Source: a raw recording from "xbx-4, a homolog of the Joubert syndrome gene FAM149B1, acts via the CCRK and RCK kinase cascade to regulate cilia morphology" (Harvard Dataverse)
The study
The authors study XBX-4, the worm homolog of the Joubert syndrome protein FAM149B1, in sensory cilia. They filmed GFP-tagged XBX-4 in amphid, phasmid and AWA cilia of wild-type and dyf-18 mutant worms, to make kymographs and measure particle velocities. DYF-18 is the worm's CCRK kinase.

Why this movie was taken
It is one of the dyf-18(ok200) recordings of the AWA olfactory neuron's cilia, in a live head. Grey is XBX-4::GFP, expressed from a gpa-4-derived AWA promoter (promoter and tag order inferred from the file name); dendrites and tissue autofluorescence may also appear. Single plane, 488 nm, 66 frames 0.301 s apart, 0 to 19.6 s; 512 x 512 px, 0.133 µm per pixel. No stimulus is recorded; age, immobilisation and orientation are unknown. Frames are lightly smoothed, with fixed contrast, gamma 0.5 and no bleach correction; bright spots may clip. The stack was probably motion-aligned, so shifting black edges and whole-image jumps or rotations can be artefacts. The deposit includes recordings used for kymographs and ones filed as not moving or discarded; which group this belongs to is not stated.

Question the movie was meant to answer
Where is XBX-4::GFP in AWA cilia of a dyf-18 mutant, and does any of it move along them; if so, in which direction and how fast?

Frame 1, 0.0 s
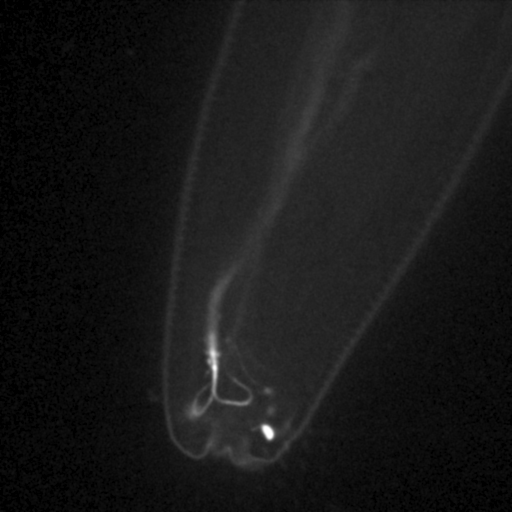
AWA is an olfactory neuron whose dendrite runs to the nose and ends in a cilium that normally fans into many fine branches within the amphid sheath glia. Cilia are built by intraflagellar transport (IFT): kinesin-2 motors carry cargo from base to tip, and dynein-2 returns it. In earlier work, DYF-18 (CCRK) acted upstream of the MAK-family kinase DYF-5, and loss of either elongated cilia and altered AWA's complex ciliary shape [PMC9391949]. This recording asks whether XBX-4 still enters such a cilium, and whether it travels there like IFT cargo.

XBX-4::GFP clearly enters. The protein fills the distal dendrite diffusely, concentrates in one or two spots with short side projections, probably around the ciliary base, and continues along a stalk several micrometres long. The cilium then splits into two main processes that bend into loops, one hooking back away from the nose tip. That simple, curled shape fits the known dyf-18 defect, though one focal plane could miss fine branches. Fainter processes alongside may be the other AWA. The very bright body at the nose tip is unidentified.

XBX-4 runs along the ciliary shafts without gaps, so much of it may be spread along the axoneme or membrane. It is not uniform, though: the looped process carries two slightly brighter stretches, one about 2 µm beyond the split and one just before the outer bend. These could be clusters of transported protein, but a single frame cannot show whether they move.

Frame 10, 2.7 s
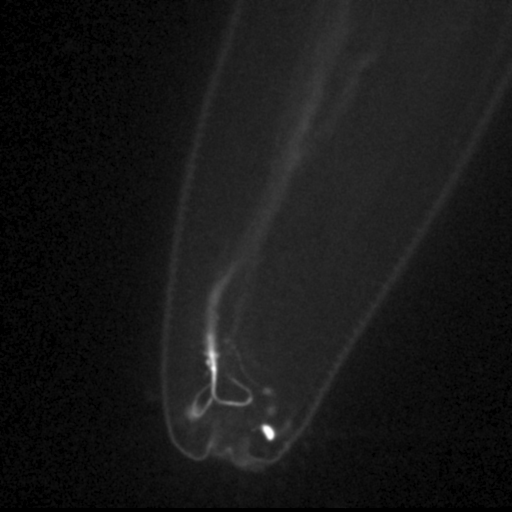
AWA is carrying XBX-4 slowly outward along its looped cilium while a large pool stays at the presumed base. Both brighter stretches on the looped process advance toward its distal end in these 2.7 s, each by roughly 0.5 to 0.7 µm, or about 0.2 to 0.25 µm/s. The one that began just before the outer bend has now reached it, which is why the bend looks more patchy than at the start. Two patches keeping their separation as they advance look like directed transport rather than diffusion. The pace is slow: other amphid and phasmid cilia show anterograde IFT of about 0.75 µm/s in the middle segment and 1.2 µm/s distally, and 0.5 µm/s when kinesin-II works alone [PMC3112216]. These may be heavy or intermittently held clusters of XBX-4.

On the other process, fainter streaks run along the returning limb toward the turn at about 1.2 µm/s. If that limb is the distal part of the process, as its hook suggests, this is retrograde and close to known dynein-2 speed.

The two basal spots and their side projections keep their order and spacing, so that protein is probably docked or retained, although molecules could still exchange. A bright patch just beyond the split on the other process also barely moves. Neither process changes length.

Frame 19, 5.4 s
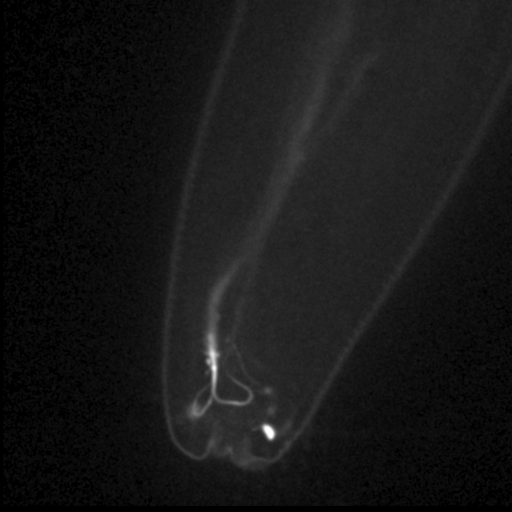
XBX-4 keeps moving distally along AWA's looped process, so the changing pattern there is largely transport. The patch that reached the outer bend at 2.7 s has rounded it by 5.4 s, leaving a more even signal behind, while the following patch has advanced to about midway along the shaft and makes that stretch the brightest. Each covers about 0.7 to 0.8 µm in 2.7 s, again close to 0.3 µm/s, well below usual worm kinesin-2 speeds. The bend is therefore a place XBX-4 passes through, not a fixed accumulation site.

Fainter XBX-4 signals also travel the other way. On the recurved arm they run back toward the bend at about 0.8 µm/s, and on the other process's returning limb they run toward the turn at about 1.2 µm/s. These are probably smaller loads returned by dynein-2. Movement in both directions on one process is hard to explain by a change of focus.

On the other process, a distinct patch still lingers just beyond the split, as if waiting or bound there. The two main spots and their side projections keep their spacing, strengthening the case for retention at the base. Both processes keep their shape, so no growth or remodelling is visible on this timescale.

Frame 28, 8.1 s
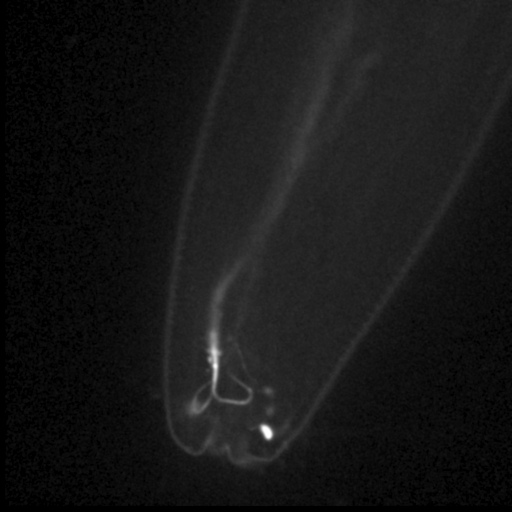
XBX-4 is still advancing along both AWA processes. On the looped one, the leading patch is now about 1 µm past the apex of the outer bend, so the compact spot seen there at 8.1 s is protein that was approaching the bend at 2.7 s. The following patch has moved from midshaft toward the bend by nearly 0.9 µm but has not reached it. Both move at about 0.25 to 0.3 µm/s.

On the other process, the patch that lingered just beyond the split has set off toward the turn. It covers almost 1 µm here and moves at roughly 0.35 µm/s once under way. A pause followed by steady movement suggests that XBX-4 can be held at the split, perhaps where axonemal microtubules diverge, and then be picked up by a motor. The two processes point in different directions, yet the bright patches on both move away from the base, which excludes simple drift of the head. A faint retrograde signal also crosses the recurved arm toward the bend at about 0.8 µm/s early in the interval.

The basal spots and their projections keep their arrangement, so that pool remains retained. Neither process visibly grows or retracts.

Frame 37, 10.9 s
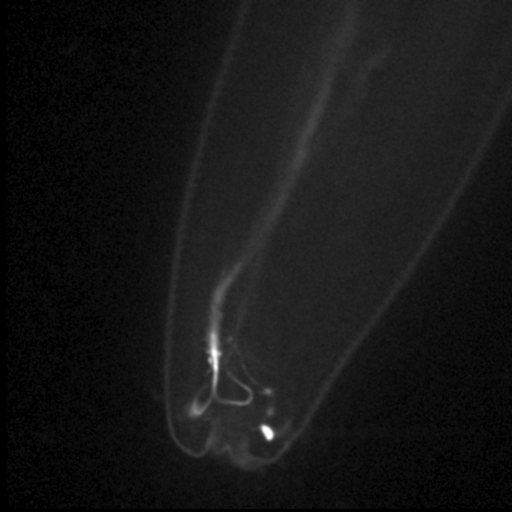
AWA keeps transporting XBX-4 through a change of focus that alters the brightness of everything else. Between 9.6 and 9.9 s, within one frame step, the proximal basal spot brightens by about a sixth while the split dims by about a fifth. Separate structures changing together that fast cannot be protein delivery, so the imaging plane has shifted through the cilium. This largely explains why the two basal spots now merge into a streak about 3 µm long and why the recurved arm and neighbouring process are clearer by 10.9 s.

The moving patches persist across the step, so focus does not create them. On the looped process the leading patch travels onto the recurved arm, about 1.6 µm past the bend apex, and the following one nears the bend from the shaft. The bend lies between them, so its own patch has smoothed out. On the other process, the patch that left the split has covered another micrometre or so and is about to enter the turn. All move away from the base at about 0.2 to 0.4 µm/s. The basal projections keep their places, so that pool still looks retained, and neither process has clearly grown; the recurved end is simply better resolved.

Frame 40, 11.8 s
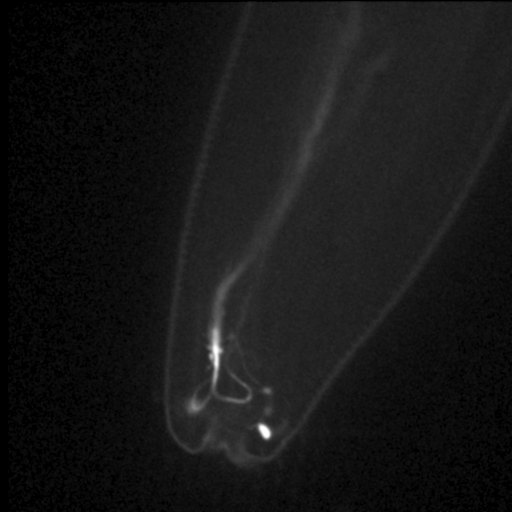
XBX-4 continues along both AWA processes over these 0.9 s, but each slow patch takes only a short step. On the looped process, the leading patch moves about 0.3 µm up the recurved arm and the following one about 0.4 µm toward the outer bend. On the other process, the patch that left the split merges with the blurred signal at the turn, so that turn brightens partly because protein has arrived. A fainter signal runs the opposite way along the recurved arm, from its far end toward the bend, at about 0.9 µm/s. Such two-way traffic on one process, slow outward and faster inward, is what separate kinesin and dynein motors would produce, although no motor is labelled here.

The nose has begun to swing. The cilium turns by about 3° in the focal plane while the proximal dendrite keeps its angle, so the base, the split and the loop shift together by a few tenths of a micrometre. The basal streak and its side projections keep their relative positions within that movement, so this pool again looks held in place.

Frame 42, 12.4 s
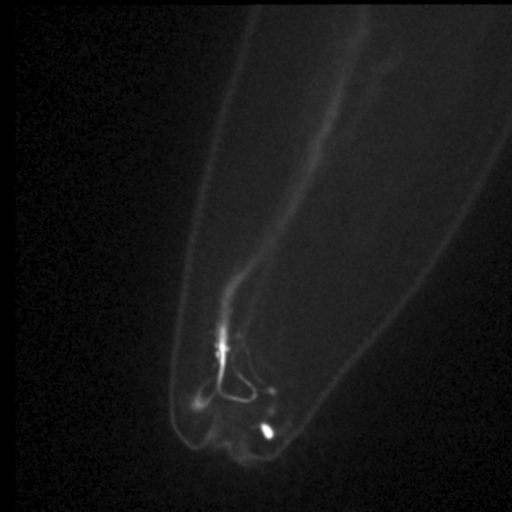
AWA's XBX-4 traffic continues while the nose swings, and the looped process looks longer than it did. By 12.4 s the recurved arm can be followed faintly toward the dendrite for another roughly 3 µm, approaching the faint neighbouring process near its small spot. Growth over that distance in 0.6 s would need about 5 µm/s, too fast for a cilium, and a weaker trace of this segment was present from the start. It is existing cilium now easier to see.

The base shifts about 1 µm while the cilium turns by another 2 to 3°, with the proximal dendrite barely rotating, so the nose itself is bending. I earlier suggested the faint processes might be the other AWA; some may instead belong to this cilium, although overlap in projection could mimic a join.

XBX-4 still moves distally on the looped process: one patch is on the recurved arm, the next is entering the outer bend, and a third has become visible about 2 µm beyond the split. The fainter inward-moving signal on the arm is closing on the first patch at about 0.9 µm/s. The basal streak and its projections keep their arrangement, so that pool still looks retained.

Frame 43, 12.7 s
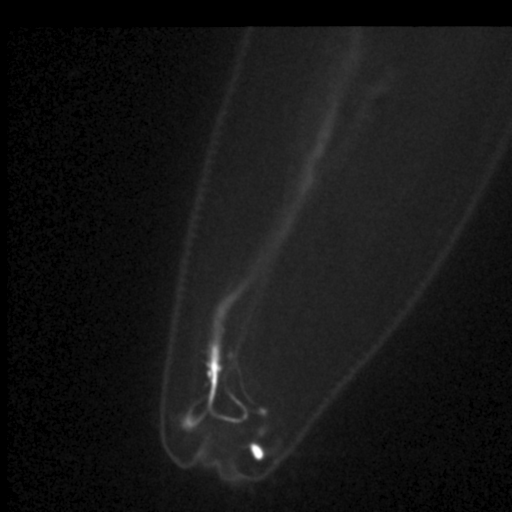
AWA's cilium and its XBX-4 pool are essentially unchanged over these 0.3 s. The whole head, including cuticle, dendrite, base, both looped processes and the nose-tip body, is displaced together by about 3 µm, and the spacing between structures is almost unchanged. Because the blank image border moves too, this is largely a realignment jump and carries no information about transport.

With that shift discounted, the faint extension of the recurved arm is still there, which supports existing cilium rather than new growth. XBX-4 sits at the outer bend as the second of the slow patches followed from the shaft, so this is protein in passage rather than a flicker of focus. At about 0.3 to 0.5 µm/s, a patch would move only 0.1 to 0.15 µm between these two frames, below what the eye can judge; the movement is clear only over longer stretches.

At the base, the side projections keep their positions and look slightly crisper, probably fine membrane protrusions or short branches that hold XBX-4.

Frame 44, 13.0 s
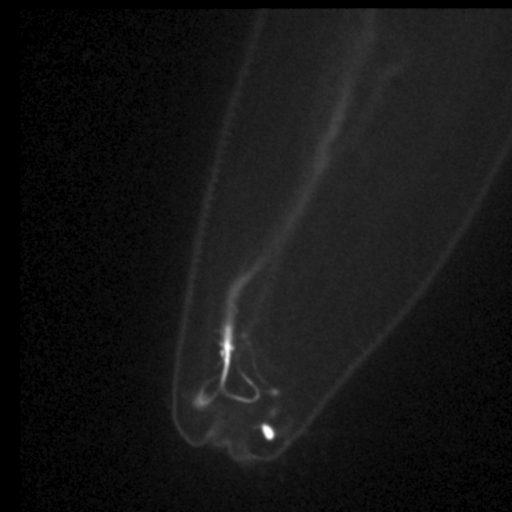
AWA's cilium and its basal XBX-4 pool again keep their arrangement over 0.3 s. Dendrite, base, both looped processes, cuticle and nose-tip body are all displaced together by about 3 µm, and the blank border moves nearly as far, so this is mostly another realignment jump rather than transport.

With the jump discounted, XBX-4 on the looped process is still spread as slow patches on a continuous background: one on the recurved arm, one at the outer bend and a weaker one on the shaft. Each advances only about 0.1 µm in one frame step. On the arm, the fainter inward-moving signal followed from the far end has now met the outward-moving patch, so the two directions of traffic share the same process. The neighbouring process fades on the dendrite side of its small spot. That fading probably reflects slight tilt out of focus, because protein leaving a stretch several micrometres long in 0.3 s would be too fast for known IFT.

The basal side projections stay in place and look crisper, consistent with XBX-4 held in fixed membrane protrusions or short branches, as proposed earlier.

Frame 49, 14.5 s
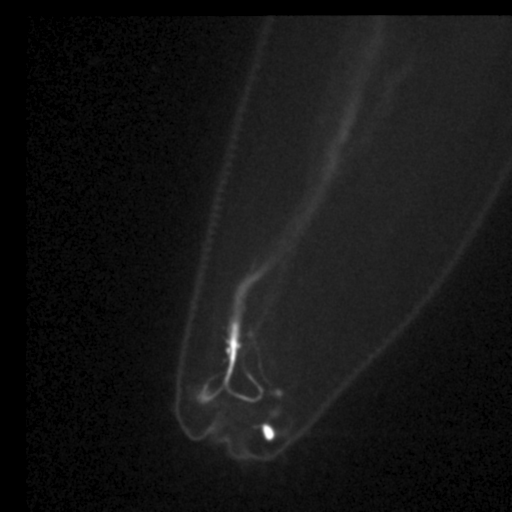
XBX-4 moves outward through three parts of AWA's looped process at once while the nose keeps bending. On the recurved arm the leading patch advances about 0.8 µm in 1.5 s, near 0.55 µm/s; the second rounds the outer bend at nearly 0.5 µm/s, and the third moves along the shaft at about 0.3 µm/s. The first two are faster than they were on the shaft. In other amphid and phasmid cilia, anterograde IFT also speeds up distally, where OSM-3 takes over from kinesin-II, though to about 1.2 µm/s [PMC3112216]. A similar change of motors is possible here, but AWA lacks clearly demarcated segments [PMC9391949], and a sloping process would distort the projected speed. Weaker unevenness in the stalk also drifts toward the split, so some of this protein is probably coming from the stalk.

The cilium turns by about another 4°, and the base shifts about 1 µm. The other process's swollen-looking end sharpens as its returning limb becomes clearer, so part of that swelling was out-of-focus curved cilium, although some XBX-4 enrichment at this turn remains. The more angular bend is explained by the swing without remodelling. The basal projections keep their order, still favouring fixed protrusions or short branches.

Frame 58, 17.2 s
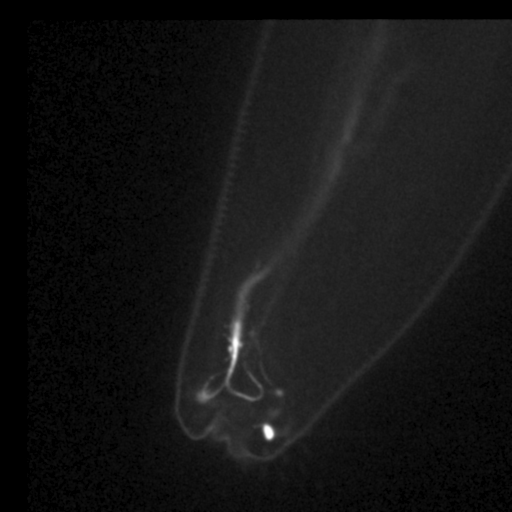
AWA moves XBX-4 outward on both processes over these 2.7 s while holding its basal pool in place. On the recurved arm the leading patch runs another 1.7 µm, about 0.6 µm/s, and weakens as it nears the far end that is still in focus. The second patch leaves the outer bend at nearer 0.3 µm/s, and the third covers most of a micrometre along the shaft.

On the other process, the small spot on the returning limb is a travelling XBX-4 particle. It emerged about 1 µm beyond the turn near 14.5 s and has since moved roughly 1.2 µm along the limb, away from the turn, at about 0.45 µm/s. It may be the patch that entered the turn near 11.5 s, now re-emerging, but the blurred turn hides the connection. Its direction supports this limb being the distal part of the process. XBX-4 at the turn also looks more compact, so local enrichment there is possible, though cilium curving along the viewing axis would look bright too.

The base moves only a few tenths of a micrometre and the nose has nearly stopped turning. The basal projections keep their order, as fixed protrusions should.

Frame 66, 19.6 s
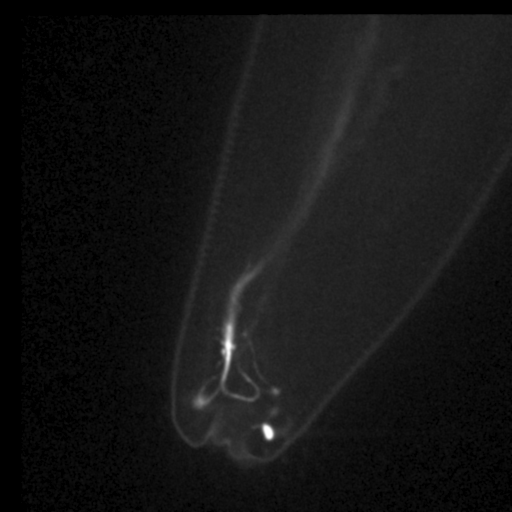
AWA ends the recording with XBX-4 still concentrated around the presumed ciliary base and still travelling outward along both processes. The brighter stretch on the recurved arm, about 2.5 µm past the bend apex at 19.6 s, is the second patch, which can be followed back through the bend and along the shaft to the start of the movie. The patch ahead of it was lost near the far end of the arm around 17.5 s, by unloading, dispersal or leaving focus. The third has come most of the way along the shaft at about 0.3 µm/s. On the other process, the spot on the returning limb moves another 0.9 µm and dims where the limb approaches the stalk in projection. The patch at that process's turn persists, which keeps local enrichment possible without excluding axial curvature. The nose swings back by about 5°, without altering the order of the basal projections.

Without DYF-18, XBX-4 therefore still reaches these simple, looped cilia and moves within them in both directions. The outward patches are bright and slow; the inward signals are faint and faster. This resembles motor-driven IFT with an unusually slow outward leg, but no IFT component is labelled.

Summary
AWA reaches the nose through a dendrite ending in a sensory cilium. IFT motors build cilia by carrying cargo between base and tip; in earlier work, DYF-18 acted through DYF-5 to limit ciliary length. In this dyf-18 mutant, XBX-4::GFP fills the distal dendrite, is concentrated around the presumed ciliary base and continues along a stalk into two simple, recurved processes. That arrangement lasted from 0 to 19.6 s, with no visible growth or retraction. The basal pool kept its side projections throughout, so at least part of it is probably retained there. Along both processes, bright XBX-4 patches travelled slowly away from the base. On the looped process two could be followed through most or all of the movie, from the shaft around the outer bend onto the recurved arm, and a third appeared near 12 s. Fainter signals ran back toward the base, faster. A focus shift between 9.6 and 9.9 s changed many brightnesses at once. From about 11 s the nose swung by up to about 13 to 14°, then partly back; jumps at 12.7 and 13.0 s were largely realignment.

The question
The movie answers most of this. Location: XBX-4::GFP lies in the distal dendrite, strongest around the presumed base, and along the stalk and both processes, although no marker identifies the base or axoneme. Movement: some of it clearly moves, in both directions. Outward patches average about 0.3 µm/s on the looped process, from about 0.2 on the shaft to about 0.6 on the recurved arm; on the other process, one paused near the split and then moved at about 0.35 µm/s, and a spot beyond the turn moved at about 0.45 µm/s. Inward signals run at about 0.8 to 0.9 µm/s on the recurved arm and about 1.2 µm/s on the other process's returning limb, taking that limb as distal. The basal spots stay still when head motion is removed by the same correction. In other cilia anterograde IFT runs at 0.75 to 1.2 µm/s and retrograde at 1.1 to 1.35 µm/s [PMC3112216], so only the outward leg is clearly slow. A second dyf-18 recording also shows two-way traffic, with outward speeds of about 0.6 to 1.1 µm/s, so the slowness here is not fixed by genotype. Speeds are projected onto one plane, and many more cilia, including wild type, are needed to say what DYF-18 changes.

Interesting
1. Outward patches are bright and slow; inward signals are faint and fast. XBX-4 may travel out in large clusters and return in small loads, or the slow patches may ride a hindered motor. The difference is clear, the cause a guess. Imaging XBX-4 with OSM-6, kinesin-II or OSM-3 in a second channel would test this. In wild-type AWA, OSM-6 movement was seen mainly in the stalk and very rarely in the thin branches [PMC11593760], so traffic this far along a process is notable.

2. Short side projections at the base keep their order throughout. They could be periciliary membrane branches like those that form in AWA when IFT is lost [PMC11593760], or stunted ciliary branches. I am confident they are stable for 20 s, not of their identity. Membrane and tubulin markers, compared with wild type, would distinguish these.

3. XBX-4 rises abruptly about 3 µm on the dendrite side of the first basal spot, in all the frames shown. A compartment boundary may hold it there, or the dendrite may narrow or enter focus. The step is clear; its cause is uncertain. Co-imaging transition-zone and membrane markers, with photobleaching on both sides, would test for a barrier.

